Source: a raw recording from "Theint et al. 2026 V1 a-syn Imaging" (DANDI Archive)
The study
Lewy body dementias involve alpha-synuclein aggregates in cortical neurons and impaired visual perception. The authors inject primary visual cortex (V1) of Thy1-jRGECO1a mice with alpha-synuclein pre-formed fibrils, which seed aggregates, or a control solution, then image the awake mice through a cranial window over the following months.

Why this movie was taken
It is one of many recordings of spontaneous and visually evoked activity. Here mouse 307, awake and head-fixed, faces a black screen 2 months after injection; the file does not say which injection it received. No stimulus is given. Two-photon imaging of upper-layer V1 shows jRGECO1a, a red calcium indicator that brightens when neurons and their processes fire; it does not report aggregates. Left: fluorescence. Right: dF/F in the same field against each pixel's 30th percentile, 0% (black) to +60% (white), smoothed; faint flickering grain is photon noise. Pixels are 1.1 µm, so each panel is about 0.4 mm wide. The clip is 59.6 s (150 frames, 0.4 s apart), an excerpt of a recording of about 5 min at 10 Hz, with 4 raw frames averaged per frame, which blurs fast events. Frames are rigidly aligned; motion in depth and bleaching are uncorrected. Orientation may be rotated or mirrored.

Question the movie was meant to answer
What spontaneous activity do V1 neurons show at this time after injection, in which cells and when?

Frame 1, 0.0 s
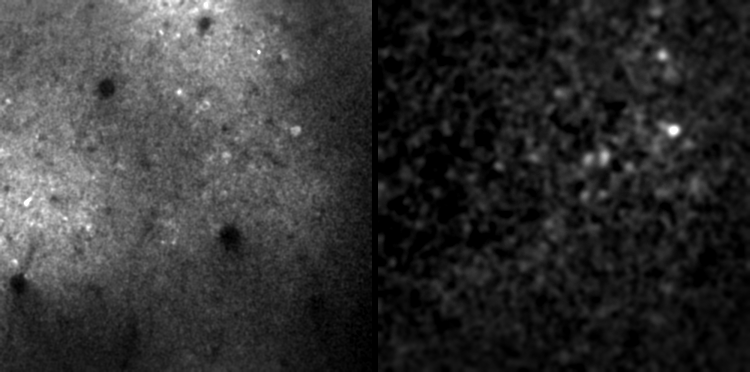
Upper-layer V1 is in a sparse, low-activity state as the clip opens: a few neurons on one side of the field carry raised calcium while most of the tissue sits near baseline. The clearest is a compact, soma-sized cell that is bright in both fluorescence and dF/F, probably at or just after a burst of spikes. A second spot nearer the field's edge and a close pair toward the centre are weaker, and the close-up region shows little beyond photon noise.

The Thy1 promoter drives jRGECO1a mainly in excitatory pyramidal neurons. Spikes open voltage-gated calcium channels, and calcium binding brightens the indicator. Dendrites and axons form the diffuse neuropil glow, and the round dark gaps about 20 µm across are probably blood vessels cut in cross-section. Tiny bright puncta without matching dF/F need not be active; jRGECO1a is known to accumulate in lysosomes.

With only a black screen, activity should reflect recurrent cortical input, thalamic drive and behavioural state such as arousal or running. The experiment asks whether seeded alpha-synuclein, which can disturb presynaptic release and excitability, alters this firing. Because the injection is unknown and aggregates are unlabelled, this clip alone can show only which cells fire, when, and whether together.

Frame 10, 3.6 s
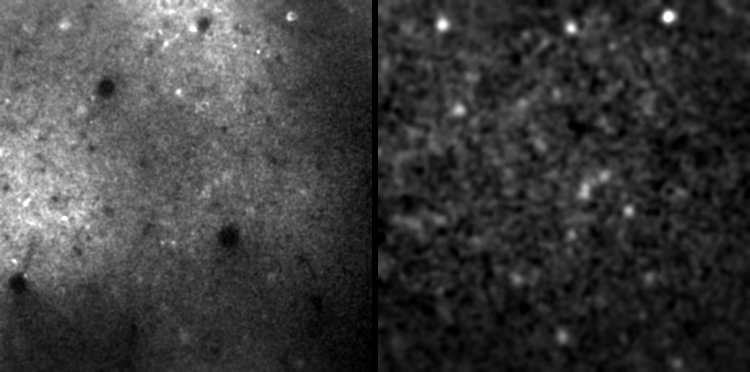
V1 activity passes from one scattered neuron to another, then broadens slightly. The cell that opened the clip is back near baseline by 0.8 s. A ring-shaped soma about 50 µm from the vessel at the far corner is bright at 0.4 and 0.8 s, weak at 1.2 s and bright again at 2.0 s. Because jRGECO1a's half-decay in V1 is about 0.4 s (PMC4846379), it probably fired two bursts. The ring is expected when the indicator fills cytoplasm but not nucleus.

Activity then gathers toward one edge. One small source is active from 1.6 s, strongest at 3.2 s and nearly gone at 3.6 s. A neuron beside a vessel rises by 2.0 s and outlasts it, and two more join by 3.2 s, leaving three well-separated cells active together.

At 3.6 s weaker sources also appear elsewhere and the diffuse neuropil signal rises across the whole field, suggesting that more axons and dendrites are active too. Shared input or a change in arousal might link them, but onsets are staggered and chance is possible.

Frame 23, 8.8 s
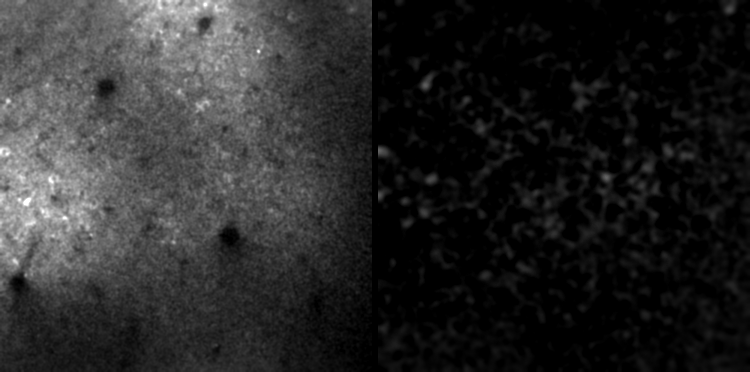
V1 keeps handing activity from one sparse set of neurons to the next. The edge cells that overlapped at 3.6 s fade between 4.0 and 4.4 s, while a different small source lights up farther into the field. By 5.2 s that one has faded and another neuron near the first vessel is bright, so their loose overlap did not grow into a population event.

One neuron behaves differently: a cell about 65 µm from the large central vessel stays active in every frame from 5.6 to 8.0 s. That far outlasts jRGECO1a's decay, so it probably fired repeatedly. As it wanes, two well-separated sources join it.

At 8.8 s the diffuse signal falls across the whole field by several percent, and few active cells remain. Vessels, dark gaps and static bright puncta keep their sharpness and contrast, so a synchronous fall of calcium in the surrounding axons and dendrites explains this better than tissue leaving focus. Ring-shaped somata stand out more simply because the haze around them thins, although a small change of plane cannot be excluded.

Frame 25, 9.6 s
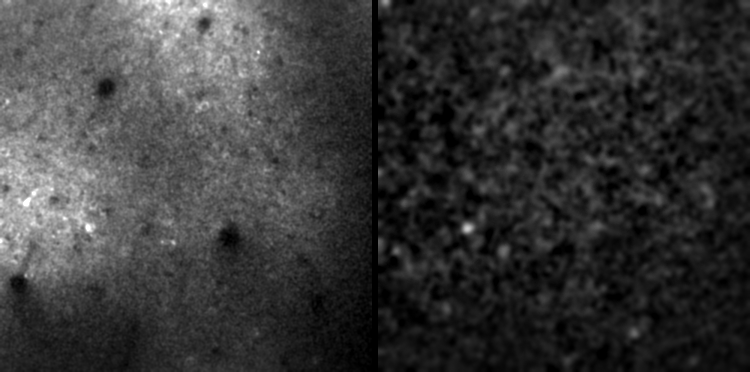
V1's diffuse activity reaches a brief trough and returns within a second. At 9.2 s fluorescence is about 13% below its level at 8.4 s in every part of the field, almost no active somata remain, and by 9.6 s it is back. Vessels and static bright puncta look the same before, during and after, so this is probably a short, synchronous lull in neuropil calcium rather than movement in depth. In V1 of other mice, neuropil signals are coherent over at least 200 µm (PMC5519560), so a field-wide fall is plausible. The cause is not visible: reduced shared input or a change in arousal are both possible, and behaviour is not shown.

One compact source about 45 µm from the first vessel brightens at 9.2 s against the lull and no longer stands out once the neuropil recovers. It may be a neuron firing while the population is quiet. At 9.6 s a different small source in the brightest tissue rises in both fluorescence and dF/F, probably a new burst. No widespread somatic firing follows the recovery.

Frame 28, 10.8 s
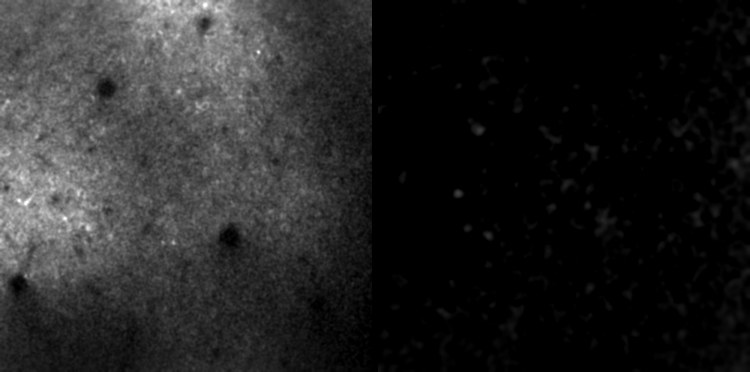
V1 produces a brief, local scatter of activity before a second field-wide lull. At 10.0 s several small, separate sources brighten in the central and far part of the field, the strongest a compact source that is back near baseline by 10.4 s, as expected of a short spike burst. A weaker neighbour about 30 µm away grows into a small cluster by 10.4 s. This could be adjacent cells sharing input or parts of one cell, but most of the tissue stays quiet.

The source that appeared at 9.6 s is nearly absent at 10.0 s and weakly bright again in the same place at 10.4 s, so it probably fired a second, smaller burst.

At 10.8 s the diffuse signal drops about 13% within 0.4 s across the whole field, and the somatic sources go with it. Vessels and static puncta remain, so a second synchronous loss of neuropil calcium is the likelier cause, though fine dark structures soften slightly and a small change of plane may add to it. Recurring under 2 s after the last lull, it suggests that input to this patch of cortex comes and goes.

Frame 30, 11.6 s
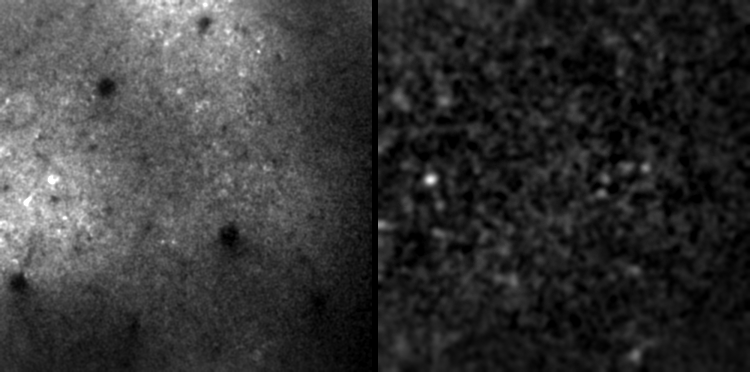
V1 returns to sparse firing as soon as the second lull ends. By 11.2 s the diffuse neuropil signal is back near its earlier level across the field, so axons and dendrites throughout the patch regained calcium together, within 0.4 s.

A compact source about 50 µm from the central vessel is bright in both fluorescence and dF/F at 11.2 s and has mostly faded by 11.6 s, consistent with a short spike burst that began as the neuropil recovered. The same cell was active at 8.0 s, so it is probably being recruited again. Weak, separate sources persist around it, perhaps neighbouring cells sharing input.

As it fades, a source in the brightest tissue climbs from weak at 11.2 s to one of the strongest at 11.6 s, so new firing is likely. The handover shows no field-wide recruitment of somata even though the neuropil recovered everywhere.

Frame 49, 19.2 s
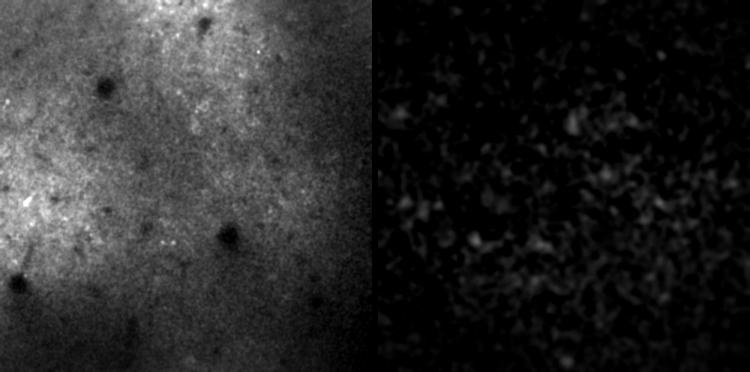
V1 drifts into a quieter stretch broken by isolated bursts, then recruits a small, dispersed group of neurons. The source that peaked at 11.6 s is gone by 12.8 s. At 12.4 s a neuron on the far side and the cell that fired repeatedly at 5.6-8.0 s are active, and at 13.2 s a single neuron in the dim tissue beyond the central vessel flares for one frame to more than 50% dF/F. Few sources follow between 14.0 and 15.0 s.

At 16.8 s a weak pair appears on the far side. By 18.0 s three cells, 65 to 125 µm apart, are active together. One of them also fired at 4.4 and 6.8 s, so it is probably the same neuron bursting again. Shared input could explain the overlap, but chance remains possible.

All have faded by 19.2 s, leaving dim, broad patches. The diffuse neuropil signal is several percent lower than at 11.6 s, while vessels and static structures are unchanged, so less background input is likelier than a focus change, with slow bleaching a possible contributor.

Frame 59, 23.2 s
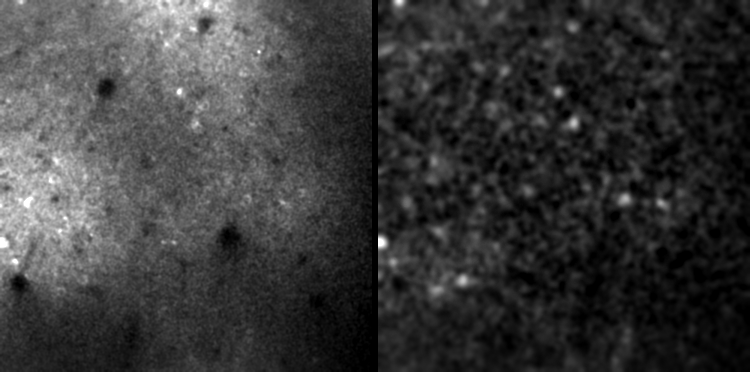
V1 shifts from one or two strongly firing neurons at a time to weaker activity spread across the field. At 20.0 s a soma in the brightest tissue lights up together with a small source about 65 µm from the central vessel. By 20.4 s both have dimmed, while a neuron near the corner vessel becomes the brightest cell.

The first soma is lost by 21.2 s and shines in the same place at 22.0 s, at least as strongly as before, so it probably fired a second burst. The source near the central vessel also repeats, brighter still, at 22.8 s.

The diffuse neuropil signal sinks across the field at 21.2 and 22.4 s, with vessels and static structures unchanged, so these look like two further brief lulls in shared input rather than movement. By 23.2 s it has risen almost everywhere, with at least eight separate sources, the strongest near the corner vessel and its edge of the field. Neuropil and somata rising together fits shared input or arousal recruiting this patch, though each cell responds only weakly.

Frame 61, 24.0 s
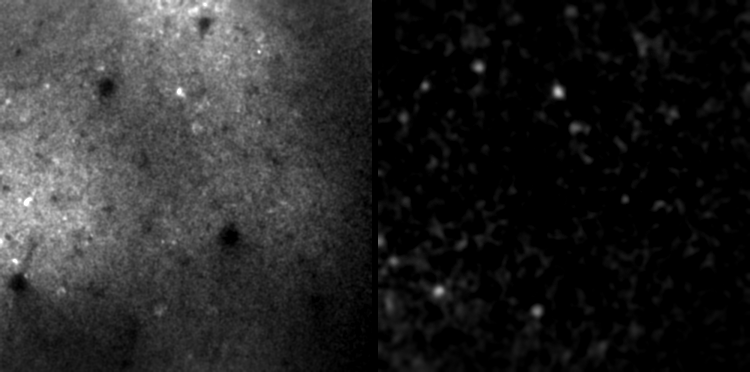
V1's diffuse rise at 23.2 s turns into firing in a dispersed set of neurons rather than fading. By 23.6 s the neuropil signal has fallen back, yet more somata are active: about 13 sources, most of them already faintly raised at 23.2 s. The strongest is a ring-shaped soma beside the corner vessel that also fired at 0.8 and 2.0 s. A neuron about 25 µm from the upper-left vessel flares, and a cell near the central vessel brightens. Firing within the same second could reflect shared input.

At 24.0 s the neuropil signal falls further across the field. The upper-left neuron and the first ring persist at about half strength, as expected of jRGECO1a decay after a burst. A second ring-shaped soma farther from the corner vessel holds its level and the compact source in the upper-centre tissue brightens, so these two are probably still firing. The central cell almost vanishes, so its burst was short. Static structures keep their contrast, so focus is unlikely to decide which of these cells are visible.

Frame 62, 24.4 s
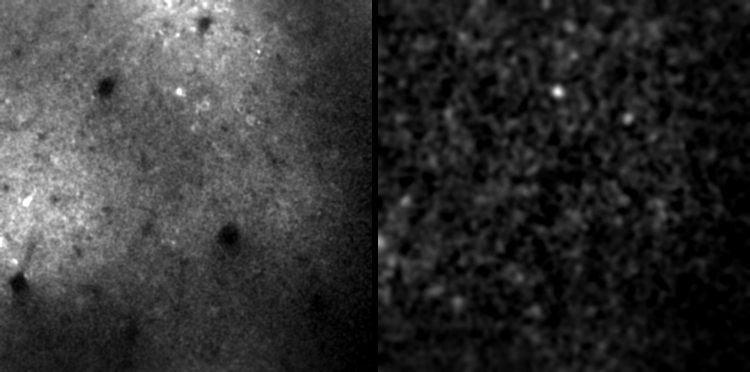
V1 falls back to very sparse somatic activity while its neuropil recovers, with two clearly active sources left about 80 µm apart. The diffuse signal rises across most of the field within 0.4 s, so axons and dendrites regain calcium together without many somata joining yet.

The compact upper-centre source stays bright in the same place through both the lull and the recovery, which points to sustained or repeated firing. A second cell, near baseline at 24.0 s, now rises, and fluorescence shows a ring-shaped soma there, so it probably just fired.

The upper-left neuron and the ring-shaped soma beside the corner vessel are lost, and the farther ring nearly so. They had been bright for two frames, so decay of calcium after short bursts explains their loss. These cells therefore probably did fire within the same second, though they fired at different strengths and for different lengths of time.

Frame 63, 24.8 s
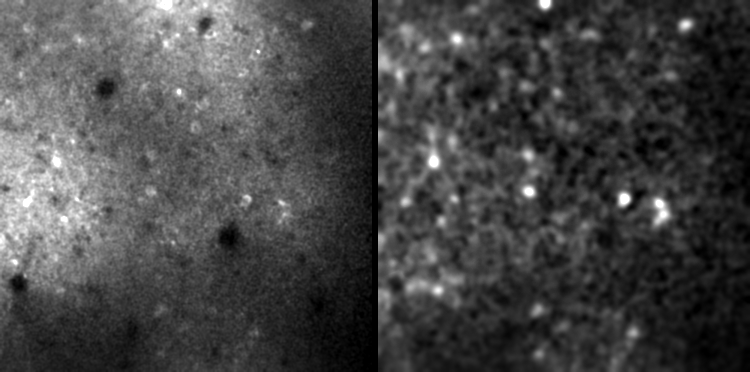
V1 fires a population event. Within 0.4 s activity jumps from about five sources to nearly thirty, spread over every part of the field, and the diffuse neuropil signal rises about 8% to its highest level so far. So many cells at once is more than independent firing at these neurons' own rates would give, so a shared drive is likely: recurrent excitation, thalamic input or arousal could each supply it. Only about four of these cells were active at 24.4 s.

The strongest include a cell near the central vessel with a close pair beyond it, a cell toward the centre, one near the upper far corner and a soma in the bright left-hand tissue. Several are clear in fluorescence too, as rings with dark nuclei.

The left-hand soma also shows thin processes running from it, probably dendrites. Back-propagating spikes or strong synaptic input could raise calcium there. Vessels and fine dark structures stay as sharp as before, so newly visible somata are best read as neurons filling with calcium. The persistent upper-centre source has dimmed, so its burst is probably ending.

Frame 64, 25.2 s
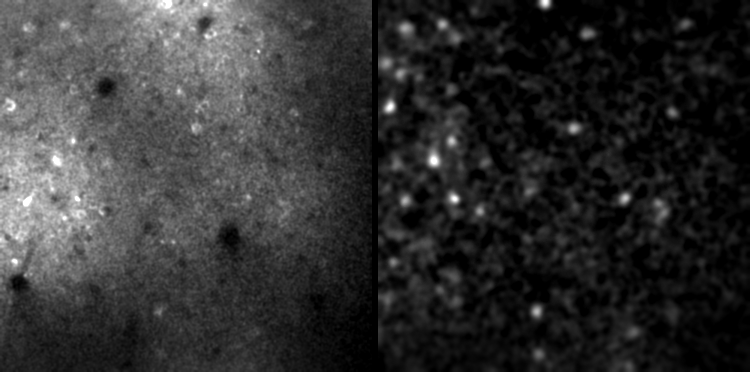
V1's population event continues while its background input subsides. About 25 sources are active at 25.2 s, and 17 of the 28 seen 0.4 s earlier are still raised, so this is sustained co-activity rather than a one-frame flash. The diffuse neuropil signal falls by roughly a tenth, back to an ordinary level rather than a trough, so somata stay active after the shared input has passed its peak.

Membership also shifts. A ring-shaped soma at the left edge and another far from the corner vessel brighten strongly, and further cells appear in the bright left-hand tissue, so recruitment is staggered. The left-hand soma and the upper-edge source stay bright.

The cell near the central vessel is still active at about half strength, while the pair beyond it and another central cell have mostly faded, as expected of short bursts. The left-hand soma's thin processes dim faster than its body, consistent with briefer calcium in thin dendrites. Vessels look unchanged throughout.

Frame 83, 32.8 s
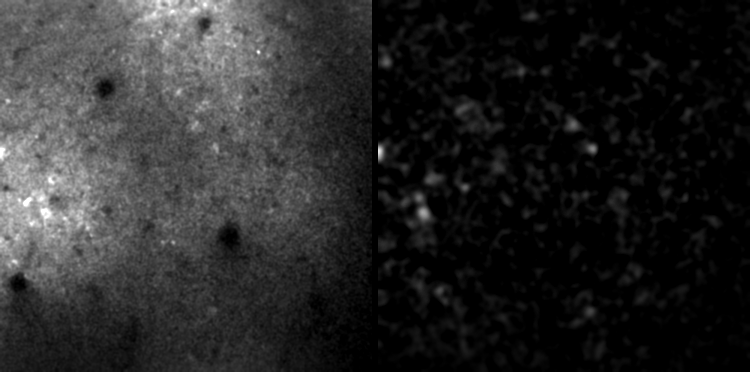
V1's population event lasts about 1.2 s and is followed by near-silence. At 25.6 s some 23 sources are still active, falling to ten at 26.0 s and two at 26.4 s. The left-edge soma peaks at 25.6-26.0 s and is the last strong cell to fade. By 26.8 s almost no soma is active and the diffuse neuropil signal is about 20% below its 24.8 s peak, across the whole field. Such a rebound lull could reflect synaptic inhibition, afterhyperpolarization or withdrawal of input; the movie cannot tell which.

Background signal recovers by 27.6 s, when a compact neuron about 50 µm from the left-edge soma fires strongly and then fades by 28.4 s. Weak, scattered sources follow, about ten at 28.8-29.2 s, mostly in the central and far field. Around 31 s two cells from the event, one at the left edge and one near the central vessel, flare weakly again.

By 32.8 s a left-edge source, a close pair in the brightest tissue and two weaker central sources stand out. Each is weak, so this is a return to sparse firing.

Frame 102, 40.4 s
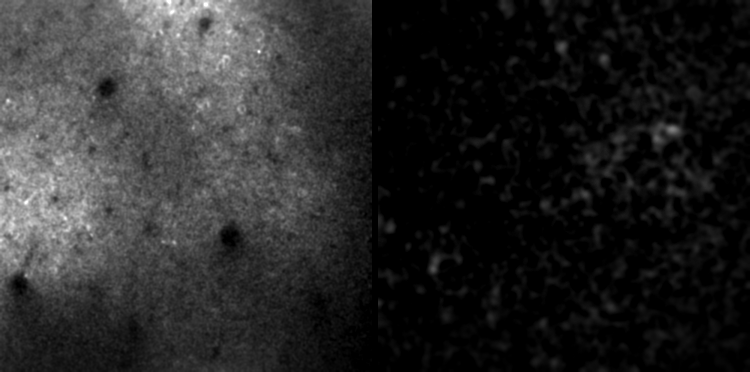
V1 passes through two more lulls and a stretch of brief, scattered firing. The compact left-edge neuron that fired at 27.6 s flares again at 33.2 s. The diffuse neuropil signal then sinks across the whole field at 33.6 s and again at 34.8 s, when no active soma can be found. It recovers by 35.2-35.6 s. Vessels stay equally clear throughout, so these again look like synchronous quiet in the local network.

Firing resumes cell by cell. A central neuron is active at 35.6-36.0 s and another at 36.4 s. At 37.2 s a neuron in the upper bright tissue fires, and by 37.6 s about a dozen well-separated sources are active, a modest co-activity that is gone by 38.8 s. At 39.2 s two neurons about 200 µm apart, one in the tissue beside the upper-left vessel and one near the central vessel, are active together, then near baseline by 40.4 s. The central one fired repeatedly at 5.6-8.0 s.

At 40.4 s a close pair on the far side is weakly active within a faint, broader rise in dF/F, which local neuropil input could produce.

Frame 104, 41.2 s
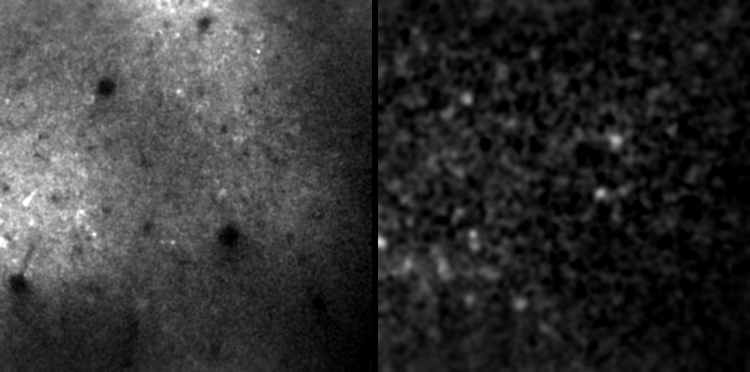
V1's modest activity on the far side gives way within 0.4 s to a wider scatter of sources, strongest between the left edge and the corner vessel. At 40.8 s the close pair brightens and a second source appears toward the centre, while faint, thin, dendrite-like lines show nearby in fluorescence. One member of the pair lies where the clip's opening cell fired at 0.0 s, so it is probably that neuron again. By 41.2 s these have faded. Instead, a left-edge source, a close pair near the brightest tissue, a soma beside the upper-left vessel and two central sources stand out, several of them in fluorescence too.

The diffuse neuropil signal rises at the same time, more on the left than on the right, where most of the new sources also lie. Local input reaching that part of the patch could recruit these neurons together, and arousal could contribute. Vessels and dark structures are unchanged, so uneven focus is unlikely to account for it. Only about eight cells are involved, so chance overlap remains possible.

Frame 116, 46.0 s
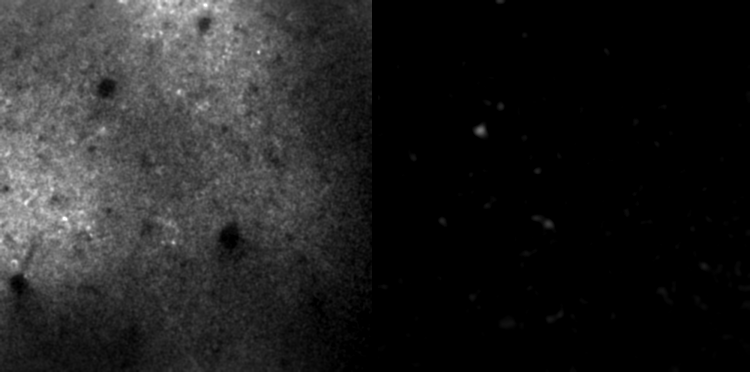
V1 returns to sparse, sequential firing and then falls into its deepest lull so far. The central source already active at 41.2 s peaks at 41.6 s, and at 42.0 s a compact neuron between the upper-left vessel and the brightest tissue flares. Both are bright in fluorescence too and largely gone by 42.8 s, as expected of short spike bursts. Two other sources follow at 43.6 s, with a faint, thin streak that may be an active dendrite or axon, and a different central cell at 44.4 s.

By 45.2 s a ring-shaped soma near the corner vessel brightens, having been fainter from 42.8 s, so new firing is likely. It fades by 45.6 s, when the cell about 65 µm from the central vessel, active in several earlier bouts, is the brightest source.

At 46.0 s the diffuse signal drops by about a tenth across the whole field and nearly all somatic activity stops. Vessels and most fine structure stay in place, favouring network silence, though an elongated bright structure dims at the same time, so some movement in depth may contribute. The main spot left lies where a source stood out in the lull at 9.2 s.

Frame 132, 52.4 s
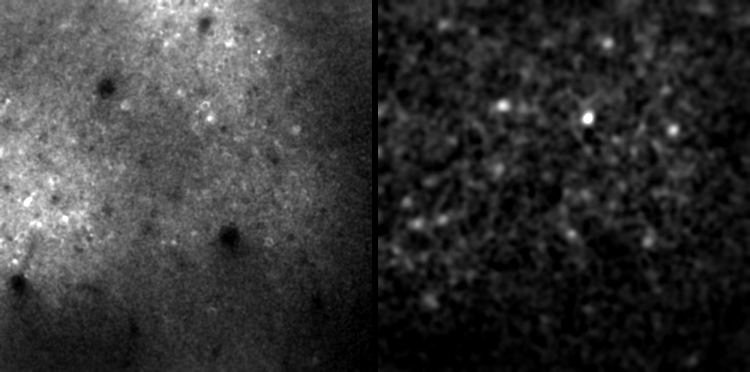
V1's lull deepens at 46.4 s, to about 15% below the level at 45.6 s with no active soma, and then lifts within 0.4 s. Weak sources return from 46.8 s and shift places. Another brief, field-wide fall in neuropil signal follows at 48.4 s, recovering by 48.8 s.

At 50.4 s about 14 sources are active. Two neurons about 85 µm apart, one in the brightest left-hand tissue, are brightest in dF/F and clear in fluorescence, so both probably fired, and a ring-shaped soma in the dim tissue beyond the central vessel flares in the same frame. By 51.2 s the left-hand cell is near baseline while its partner persists weakly, perhaps after a longer burst. Background dF/F is lower on the far side at 50.4 s, suggesting regional differences in neuropil input.

By 52.4 s neuropil rises again and three other cells, roughly 95 µm apart, are strongest together, one beside the upper-left vessel. One of them lies where the clip's opening cell fired. Shared input could explain this. A ring-shaped soma adjoining the brightest cell shows little dF/F, so visibility alone does not mean firing.

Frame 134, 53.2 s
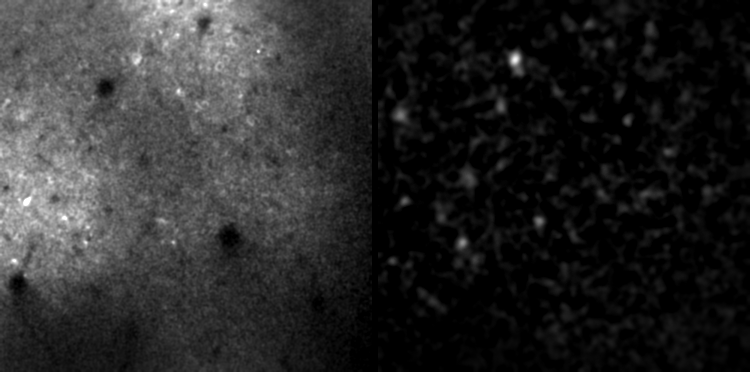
V1's brief three-cell co-activity breaks up within a second, and one neuron takes over as the neuropil signal subsides. At 52.8 s about 14 weaker sources are spread over the field. The cell beside the upper-left vessel outlasts its two partners and stays fairly bright, while the strongest cell has dimmed and the far one is almost gone, as expected of short bursts of different length. By 53.2 s only about five sources remain.

A compact neuron about 45 µm from the same vessel is absent at 52.4 s, appears at 52.8 s and is the brightest source at 53.2 s, in fluorescence as well. It also fired at 48.0-48.8 s. Because it climbs while background dF/F falls, it probably fired rather than being carried by the neuropil. The short extension beside it could be a proximal dendrite or a second cell. Another source, some 40 µm from the fading central cell, lasts only one frame.

The field-wide decline from 52.4 s only returns the neuropil to an ordinary level, so it marks the end of a mild rise rather than silencing.

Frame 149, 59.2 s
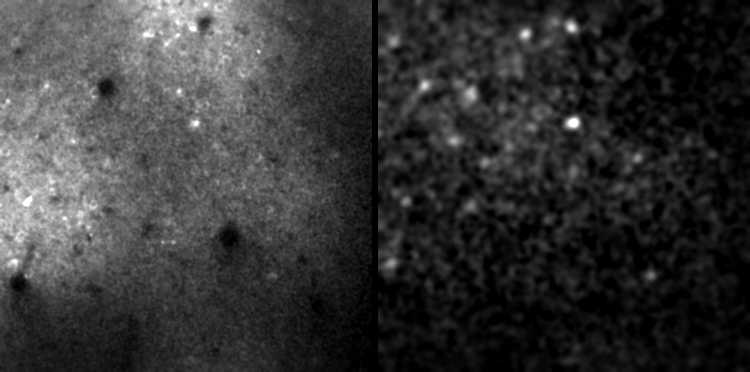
V1 stays sparse through a mild lull, then becomes active over a broader area. A central cell flares at 53.6 s, and the neuron that dominated at 53.2 s has faded by 54.4 s. At 55.2 s another cell, about 65 µm from the upper-edge vessel, lights up for one frame in both fluorescence and dF/F, a short spike burst that is over by 55.6 s. The neuropil signal is a few percent low at 55.6-56.0 s, with few active somata.

By 57.2 s background dF/F rises, most strongly on the left, where a source at the edge near the corner vessel is bright in fluorescence too. About a dozen sources are active, including a cell near the central vessel that took part in the event at 24.8 s. By 58.4 s most have faded and separate upper-left sources appear. One, modest then, becomes the brightest cell at 59.2 s, fitting continued or renewed firing.

Around it, upper-left background rises again, and a thin streak beside one source may be a dendrite. Neuropil and somata increase in the same region, so regional input or arousal is a likely cause, though no field-wide burst is established.

